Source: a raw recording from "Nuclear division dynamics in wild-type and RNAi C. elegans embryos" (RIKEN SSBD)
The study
A collection of 3D time-lapse DIC recordings of early C. elegans embryos, either wild type (N2) or with one gene silenced by RNAi, made to measure nuclear division dynamics.

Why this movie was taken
It is one recording of the collection, not selected for what it shows, and may be uneventful. The embryo has had rnr-1 (T23G5.1) silenced; this gene encodes the large subunit of ribonucleotide reductase, which makes DNA precursors. Imaging is label-free DIC: no fluorescent marker, grey levels reflect optical gradients. The six panels are six focal planes of the same embryo, 3.5 µm apart, in reading order, so a nucleus can pass from one panel to the next; there is no projection. Scale 0.158 µm per pixel. There are 178 frames, 40 s apart, from 0 to 118.0 min; time since fertilisation is not recorded, and anterior is not marked. Each frame was shrunk and divided by its median brightness, so overall brightness changes between frames cannot be interpreted. 25 frames are missing and appear black. No untreated embryo is shown alongside; wild-type embryos are in separate recordings.

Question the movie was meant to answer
When and where do nuclei appear, move and divide in an early embryo with rnr-1 silenced, and how are the divisions timed and oriented?

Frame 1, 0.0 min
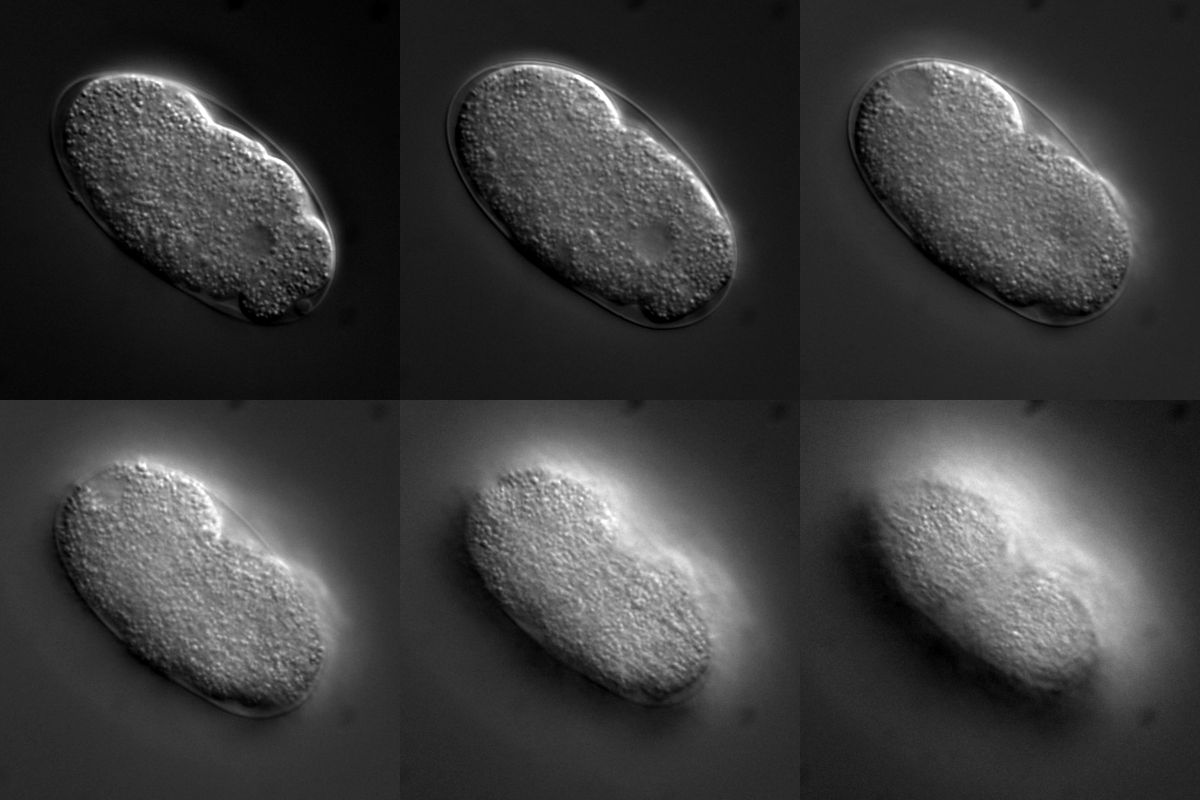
This is a fertilised one-cell *C. elegans* embryo inside its eggshell, with two pronuclei still far apart. Yolk granules fill the cytoplasm and are excluded from the nuclei, so each pronucleus shows as a smooth disc. One lies inward from one pole, and the other sits against the cortex at the opposite pole, a few microns deeper.

The cortex is contracting. Actomyosin ruffles indent the half with the inward pronucleus, while the opposite end is smooth and bounded by a deeper one-sided notch, probably the pseudocleavage furrow. In wild type, the sperm centrosome quiets the posterior cortex as PAR polarity forms. The smooth end is therefore probably posterior, with the sperm pronucleus, and the ruffled end anterior, with the oocyte pronucleus. A small sphere under the shell at the ruffled end, probably a polar body, fits this.

Normally the pronuclei meet, centre and rotate with their centrosomes, and the zygote divides unequally into AB and P1. Both pronuclei replicate DNA beforehand, drawing on dNTPs. Depleting RNR-1 should starve that synthesis. In other work, replication stress activates the ATL-1/CHK-1 checkpoint, slowing early cycles, especially P1's. The movie tests whether timing, chromosome segregation or spindle orientation suffer. Nothing here yet looks clearly abnormal; cortical polarisation appears to be proceeding.

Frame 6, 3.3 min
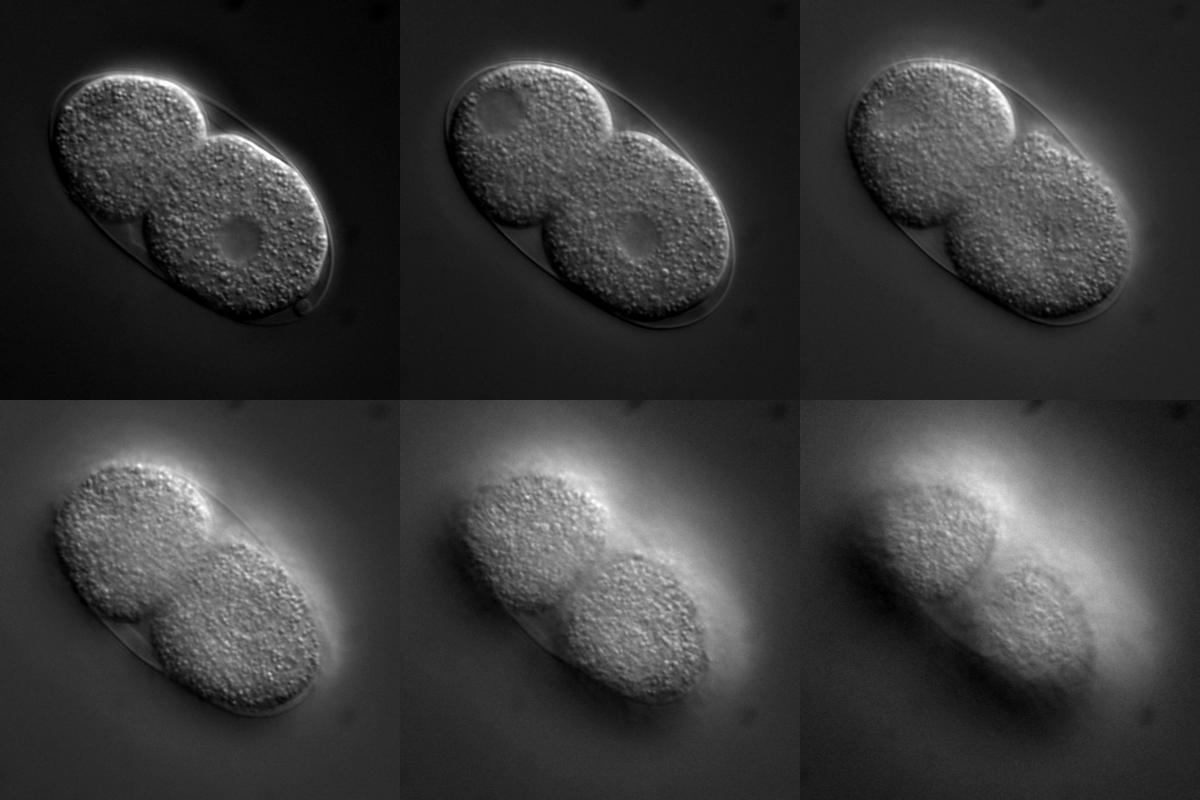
The zygote's actomyosin cortex has drawn together into a deep pseudocleavage furrow. The one-sided notch gained a partner on the opposite flank by 2.0 min, and both deepened, pinching the embryo into two rounded lobes by 3.3 min. The ruffles of the presumed anterior half disappeared progressively, as expected if contractile cortex is flowing forward and its boundary concentrates tension in a single furrow.

I still favour pseudocleavage over cytokinesis: both nuclei were already present before the furrow deepened, no spindle was seen, and no complete partition is clear in the middle planes. Relaxation of the furrow followed by pronuclear meeting would confirm this.

Both pronuclei have become larger and more sharply bounded, probably through nuclear import and swelling. The presumed sperm pronucleus has left the posterior cortex and shifted a few microns toward the oocyte pronucleus's focal plane, but the two remain well separated. DIC cannot show whether their DNA synthesis is stalled; polarity-driven contractility, at least, looks intact despite RNR-1 depletion.

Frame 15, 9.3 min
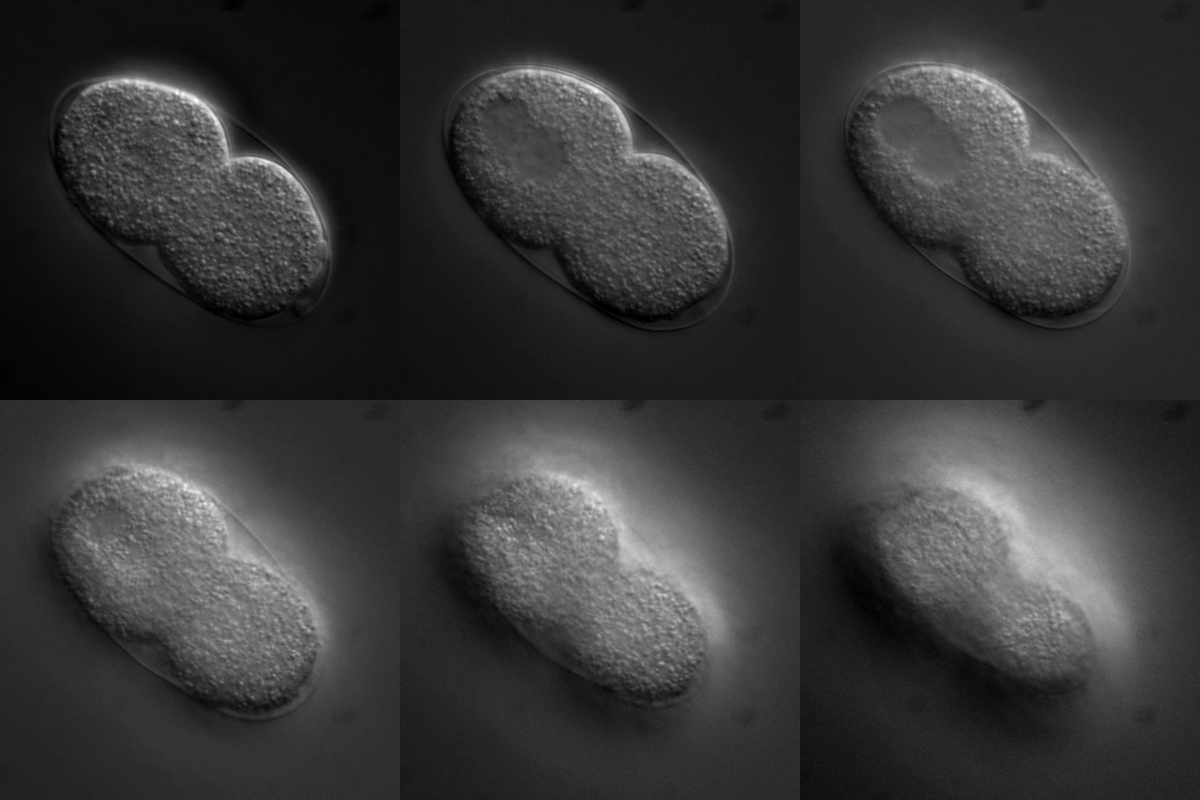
The oocyte pronucleus has crossed the zygote to meet the sperm pronucleus. By 4.0 min it had crept only 4–5 µm inward. It then covered about 12 µm by 6.7 min, when it was passing through the pseudocleavage constriction, and 4–5 µm more in the next 40 s. The two were touching by about 7.3–8.0 min, and at 9.3 min they lie side by side, deep in the presumed posterior half. The sperm pronucleus moved only slightly inward.

In wild type, dynein on the oocyte pronucleus pulls it along microtubules from the sperm centrosomes. The accelerating run towards the sperm side fits that, although the asters are not resolved here, and it supports the earlier polarity assignment.

The furrow has become shallower and never sealed, since a nucleus passed through it, which confirms pseudocleavage. RNR-1 depletion has thus not blocked migration or meeting. That was expected, because dNTP starvation with hydroxyurea leaves pronuclear migration on time and delays only the later step to envelope breakdown (PMC5058509). Both nuclei remain intact discs, and the pair has yet to centre, so DIC gives no sign of whether replication is delayed.

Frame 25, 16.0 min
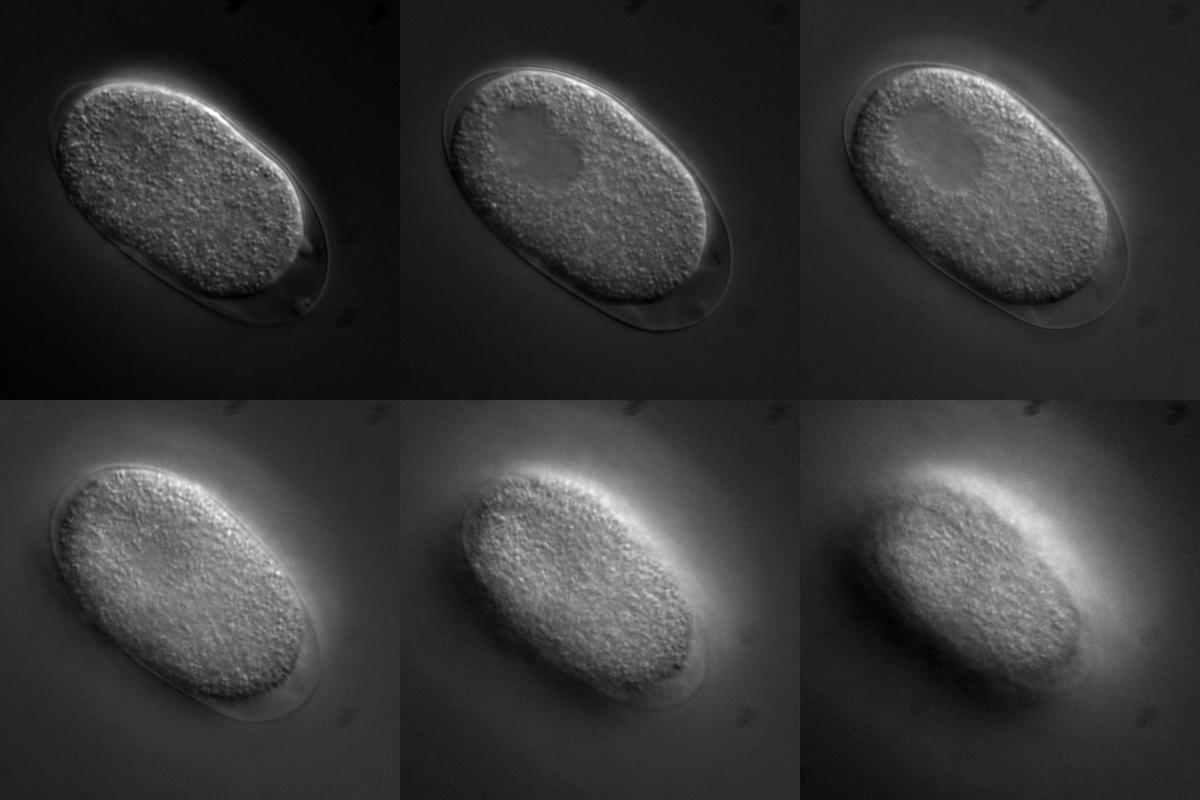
The zygote has relaxed its pseudocleavage furrow, while its paired pronuclei remain intact and have not entered mitosis. The furrow was still deep at 11.3 min, shallower by 14.0 and only shallow dents at 14.7. By 16.0 min the surface was nearly smooth, as expected when cortical actomyosin tension falls. The furrow thus outlasted pronuclear meeting by some 6 min, whereas in a wild-type recording of the collection it had almost gone when the pronuclei met. As its flanks filled out, the cell shortened and withdrew from the presumed anterior shell, exposing the small polar-body-like sphere. This looks like rounding rather than volume loss.

The pronuclei stay pressed together along the embryo's long axis, having shifted only about 3 µm toward the centre. Their shared boundary, faintly visible by 15.3 min, lies nearly across that axis. In wild type, dynein pulling on microtubules centres the pair and rotates its centrosomes, and the recording above went from meeting to envelope breakdown in about 5 min. Here, about 8 min after contact, centration is barely under way and no rotation can be discerned. A replication-checkpoint delay caused by scarce dNTPs is plausible, and rnr-1 RNAi delays envelope breakdown in other work (PMC4521082), but temperature is unknown and DIC cannot show DNA synthesis.

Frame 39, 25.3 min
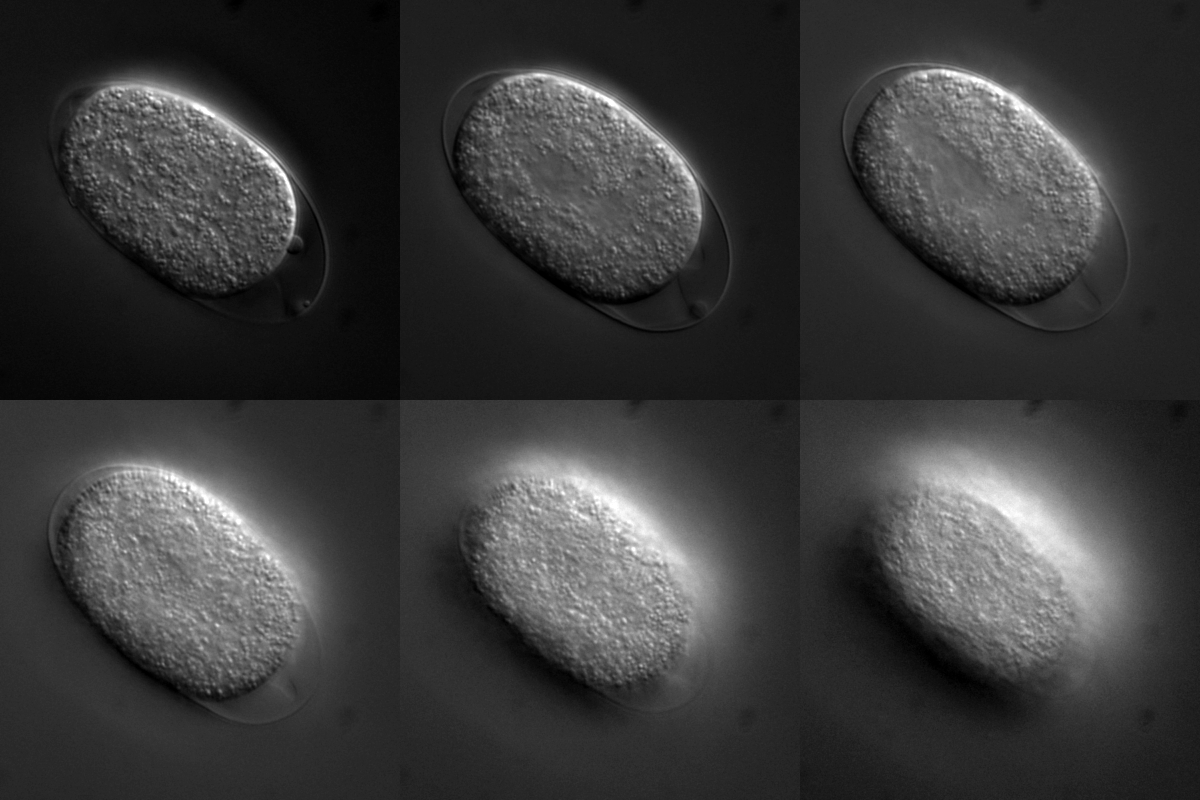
The zygote has centred and rotated its pronuclear pair and entered its first mitosis. The pair had edged inward by 17.3 min, then moved several microns to reach mid-embryo by 19.3 min. The line between the pronuclei turned as they moved: nearly across the long axis at 16.7 min, oblique at 20.0–20.7 and almost parallel to it by 22.0. Centrosomes normally sit at the ends of that boundary, so the nucleus–centrosome complex has turned close to 90° and set the spindle lengthwise.

The nuclear outlines were still recognisable at 22.0 min, had shrunk by 23.3 and were reduced to a trace at 24.0, which brackets envelope breakdown. By 25.3 min yolk granules are excluded from an elongated central zone along the long axis, probably the spindle and its asters, where microtubules keep granules out. This predicts a division across the long axis; no furrow or separated chromosome sets are visible yet.

Breakdown came about 15–16 min after the pronuclei met, against about 5 min in a wild-type recording of the same collection, so interphase or prophase was strongly prolonged. A checkpoint delay from scarce dNTPs is the likely cause, as rnr-1 RNAi delays breakdown in other work (PMC4521082), but RNR-1 depletion has not blocked mitotic entry.

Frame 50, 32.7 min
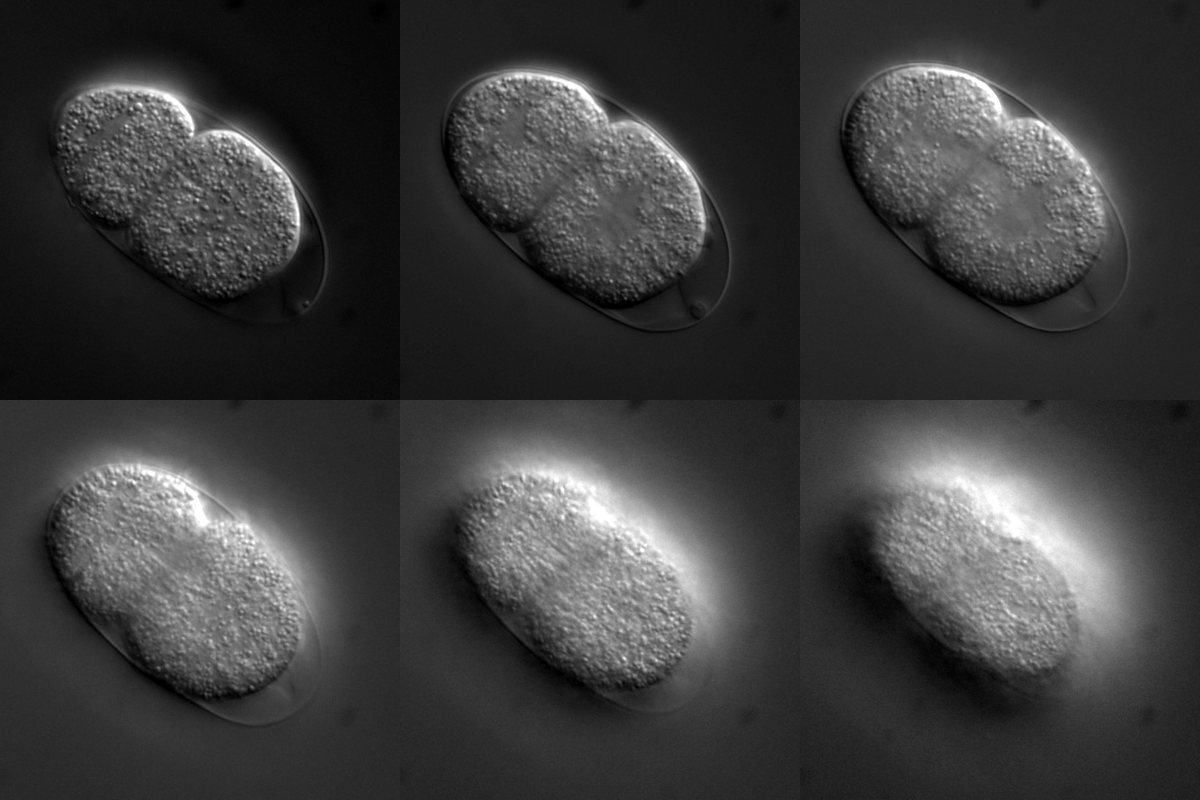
The zygote has completed anaphase-scale spindle elongation and is cleaving unequally into AB and P1. At 28.0 min a slight dent marks one flank. By 29.3 min a deep furrow has formed there with a shallower partner opposite, while a granule-free streak still runs along the long axis, probably the spindle midzone. By 32.7 min a partition crosses the upper planes, though sealing in the middle planes is not certain.

The cell at the presumed posterior is smaller, about 45% of embryo length, which supports the polarity assignment and suggests that cortical pulling displaced the spindle normally. Its clear zone flattened across the axis around 31 min while AB's stayed round, resembling the disc-shaped posterior centrosome of wild type. Neither cell has a clear nucleus about 5 min after furrowing began, when wild-type recordings already show them.

Furrowing began about 4 min after the last trace of the pronuclei, against 2–3 min in wild-type recordings. Mitosis is therefore at most slightly slow, and most of the delay lies before it. Lagging or bridging DNA would not be reliably visible in DIC, but in other work rnr-1 RNAi produces bridged chromatin that the first furrow cuts through (PMC4521082).

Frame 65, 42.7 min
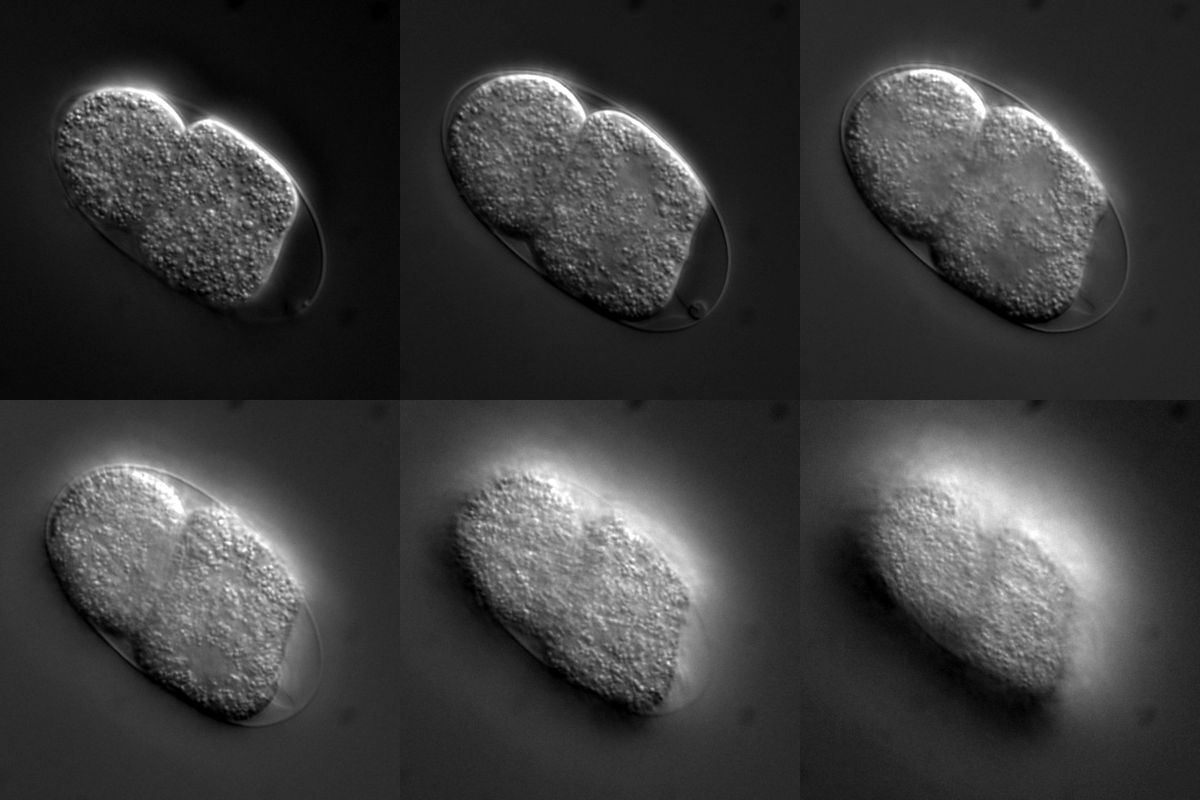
The two-cell embryo has reached its second mitotic cycle without rebuilding a recognisable nucleus in either cell. AB and P1 show only diffuse granule-poor patches throughout, whereas three wild-type recordings of the collection show sharp nuclei within about 3–5 min of first furrowing. In other work, rnr-1 RNAi leaves chromatin bridged at the first division, so that cleavage cuts through it (PMC4521082). The DNA may likewise be stretched or caught near the division plane here, though DIC cannot show it.

The partition between AB and P1 weakened but did not vanish. It crossed the upper planes clearly at 36–37.3 min. From 39.3 min the waist was shallow and one side of the boundary was hard to follow, with a granule-poor patch near it that could be an aster or trapped nuclear material. A line remained from the opposite flank at 40.0–40.7 min, and by 42.7 a boundary is sharp again in a deeper plane. Membrane therefore persisted, although a gap cannot be excluded.

By 42.7 min the cortex is contracting again: the waist has deepened and AB's anterior end has flattened, even slightly concave in one plane. Granule-poor patches lie in both halves, probably asters from duplicated centrosomes, with an AB-side pair on either side of the flattened end. This comes about 14–15 min after first furrowing began, as in wild type.

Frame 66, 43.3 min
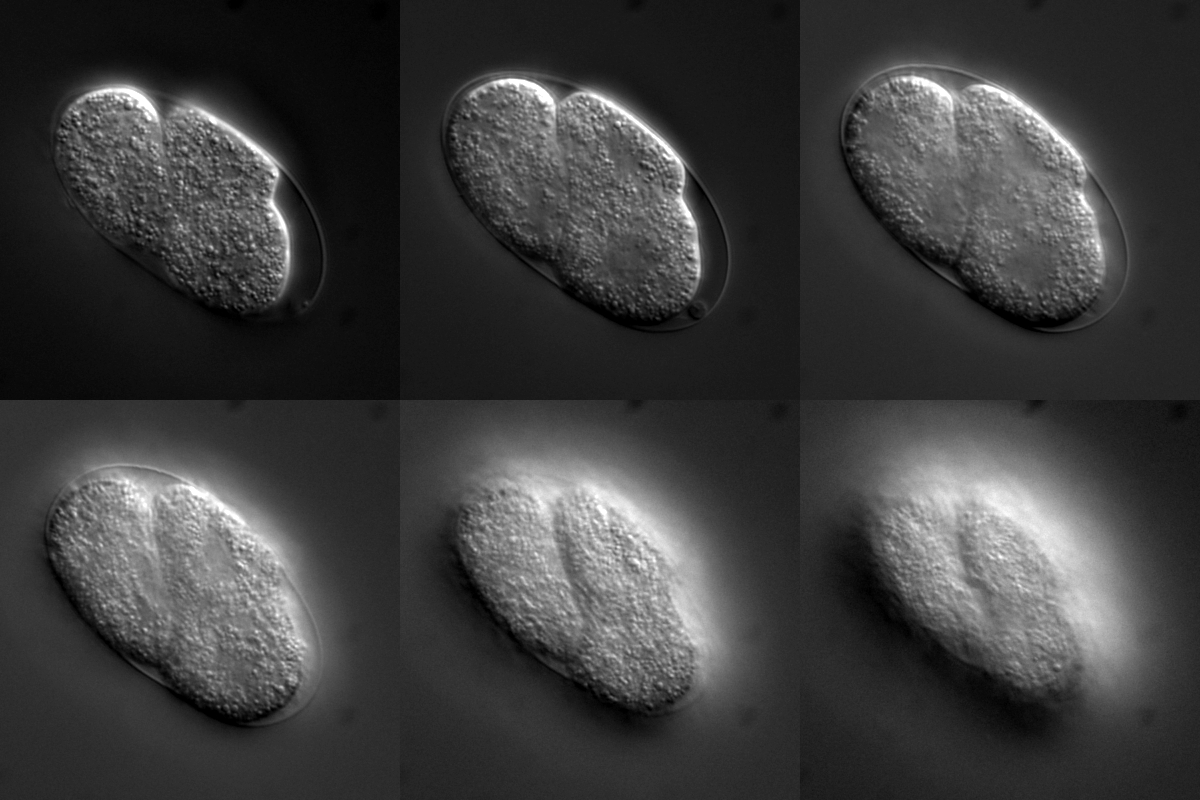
The AB cell is now beginning its own cleavage: within 40 s the broad concavity at its anterior end has narrowed into a discrete notch with rounded shoulders, clearest in the three upper planes. Granule-poor patches, probably asters, lie on either side of it. This supports a transverse, AB-like spindle, with overlapping astral and midzone signals focusing actomyosin contraction between its poles. No comparable furrow cuts P1, consistent with the normal AB-first order, though its cycle stage is unclear.

AB furrows about 15 min after the zygote did, within the 13–15 min of four wild-type recordings of the collection. So AB's cycle has not been visibly slowed, unlike the zygote's long wait for envelope breakdown. Without a recognisable nucleus, AB may have had little DNA in a form that holds back mitosis, but this is a guess.

The first-cleavage boundary has sharpened too, with a line now extending from the waist across much of the embryo in several planes. Renewed tension is probably straightening a membrane that was already there. RNR-1 depletion has not stopped cortical cycling, but whether chromosomes separated remains unresolved.

